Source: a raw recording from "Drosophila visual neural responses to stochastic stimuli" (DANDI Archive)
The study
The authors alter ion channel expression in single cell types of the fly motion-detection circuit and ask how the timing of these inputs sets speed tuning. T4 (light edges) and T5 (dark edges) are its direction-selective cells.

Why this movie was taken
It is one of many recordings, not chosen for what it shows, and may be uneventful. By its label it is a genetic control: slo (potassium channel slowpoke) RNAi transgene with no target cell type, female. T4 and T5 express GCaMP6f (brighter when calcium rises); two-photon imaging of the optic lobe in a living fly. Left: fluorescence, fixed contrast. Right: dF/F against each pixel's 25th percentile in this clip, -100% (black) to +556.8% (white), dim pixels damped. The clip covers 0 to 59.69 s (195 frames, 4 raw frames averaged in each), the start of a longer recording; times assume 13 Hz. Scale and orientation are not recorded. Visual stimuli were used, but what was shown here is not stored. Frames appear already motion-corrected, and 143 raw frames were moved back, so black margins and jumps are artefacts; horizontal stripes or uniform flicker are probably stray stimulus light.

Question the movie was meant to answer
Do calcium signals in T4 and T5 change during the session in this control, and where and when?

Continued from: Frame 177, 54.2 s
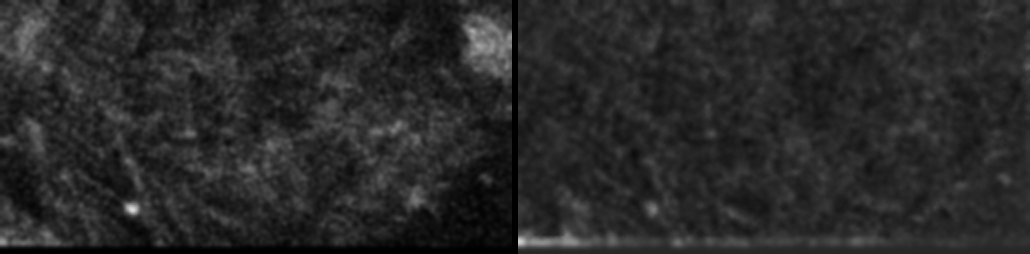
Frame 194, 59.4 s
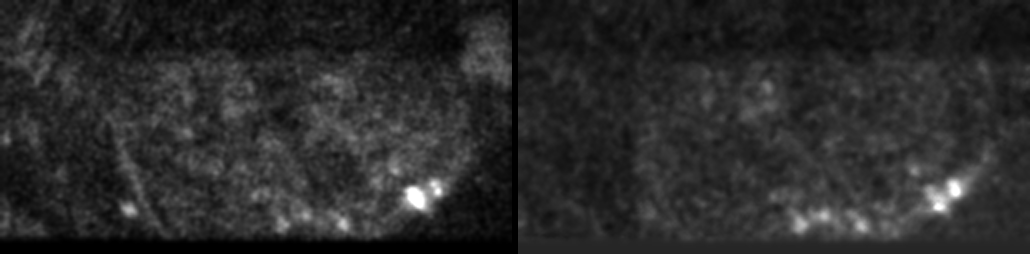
T4/T5 neurites along the lower neuropil border probably take up calcium, beginning a fifth episode after about 10 s of rest. The array stays near baseline through 56.9 s, then a flanking fibre, a spot at its inner end and a small process higher in the neuropil rise modestly from about 57.2 to 57.8 s. The fibre is strongest at 58.2 s, when the border begins to rise. By 58.5 s beads stand out around the small marginal body; by 59.4 s the fibre has faded, the beads are far above baseline, and further beads have joined along the border toward the flanking fibres.

A weak border streak also preceded the first sweep, so this may be the start of the same course, reached more slowly or seen more clearly. The early fibre need not supply the beads, because it rises and fades before they peak; it may serve the small process above.

Realignment at 59.4 s dims the upper field artificially, and depth may shift. However, the beads were already rising at 58.5 s with the flank bodies in place, favouring calcium. This makes a calcium source for the small body's earlier brightening, near 48.6 s, more plausible. The episode's course and decay remain unseen.

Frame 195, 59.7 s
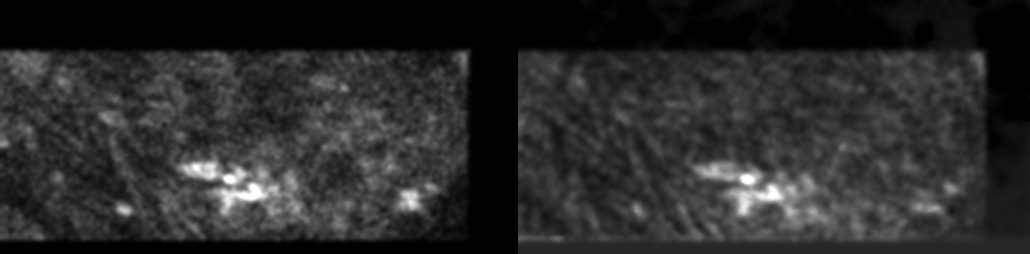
The fifth episode of T4/T5 calcium activity moves off the neuropil border and into the neuropil, toward the flanking fibres. A compact, branched group of swellings that was at baseline at 59.4 s stands far above it 0.3 s later, while the border beads fade into a diffuse, weakly raised mesh and the small marginal body dims. The group closely matches, in place and shape, the one active at 11.7 s in the first sweep, so the same neurites have probably been driven again. Successive recruitment of neighbouring columns along the first sweep's course would explain this.

The recorded field is displaced here, as it was at 11.7 s, and parallel flanking fibres sharpen, so a small depth change may add to the gain and loss. The bodies beside the flank and margin nearly keep their places after realignment, favouring calcium.

The clip ends before this group decays. Across the minute, this control shows brief, local episodes starting roughly 9 to 12 s apart, with the four completed ones returning to rest and no sustained calcium change evident.

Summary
T4 and T5 neurons report local light-edge and dark-edge motion. Preferred motion depolarises them, calcium enters, and GCaMP6f brightens. Their columns map visual space, so a moving edge should excite neighbouring neurites in turn.

For the first 11 s the labelled array stayed near rest, with changes best explained by depth movement. Compact groups of neurites then brightened in succession: from 11.1 s, lost by about 16 s; from 23.4 to 25.8 s; from 32.9 to 35.4 s; and from 45.2 to about 47.7 s. A fifth episode built from 57.2 s and was still active at 59.7 s, when the clip ended. The first two ran from the lower neuropil border to the opposite margin, the next two ran back the other way, and the fifth began again along the first course. Single sites often dimmed within 0.3 to 0.6 s as neighbours rose, fitting brief excitation followed by calcium clearance. Some flanking fibres rose alongside the groups and are probably neurites of the recruited columns. Between episodes the array returned to rest. A repeated moving stimulus is the likeliest driver: two other control flies, which share no activity with this one, show five episodes within about 3 s of these times and with the same order of directions, and a third shows the first, third and fifth. The stimulus itself was not recorded here.

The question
Yes, as far as one minute can show. Calcium in the T4/T5 array very probably changes in this control, in five local episodes starting about 9 to 12 s apart, within the neuropil, along its lower border and in flanking fibres. The frames at 13.8, 24.9 and 59.7 s show compact groups far above baseline, while those at 0 and 42.8 s show rest. Handover between neighbours at 11.4–13.8, 23.7–24.9, 33.5–35.1 and 45.2–47.1 s is the strongest evidence for calcium. The jumps of the recorded field are not the cause: landmarks and quiet tissue look the same in displaced frames, and those at 28.0–31.1 s show no active group. No sustained calcium change is evident, and the rest of the session is not shown. Changing fields and small depth shifts limit amplitudes and exact onsets. T4 cannot be separated from T5 with certainty, responses cannot be tied to individual stimuli, and slowpoke's effect cannot be judged without the knockdown.

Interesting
First, the sweeps reverse in pairs. The third and fourth took nearly the same path opposite to the first two, and the group at 59.7 s closely matches that at 11.7 s. A reversed stimulus probably excited subtypes with the opposite preference. In another laboratory T4/T5 recordings start with light and dark edges moving in four directions (PMC13211874), and a similar set here would fit. The reversal is clear, the explanation moderately sure. Stimulus logs, or imaging single subtypes in an identified lobula plate layer, could test it.

Second, the background is slightly brighter after the first and third episodes and darker after the second and fourth, by a similar or larger amount in dark, unlabelled tissue, and the same steps appear in the other controls. Stray light from a screen turned bright by a light edge and dark by a dark edge would explain this. If so, the stronger first and third sweeps would be mainly T4 and the weaker second and fourth mainly T5. This is a guess; stimulus logs would settle it.

Third, separate groups were sometimes active together, as at 13.8 and 46.5 s. They could be columns crossed by one broad edge, or branches of the same neurons in different places. Confidence in the co-activity is moderate, in either cause low. Sparse labelling and receptive-field mapping would distinguish them.

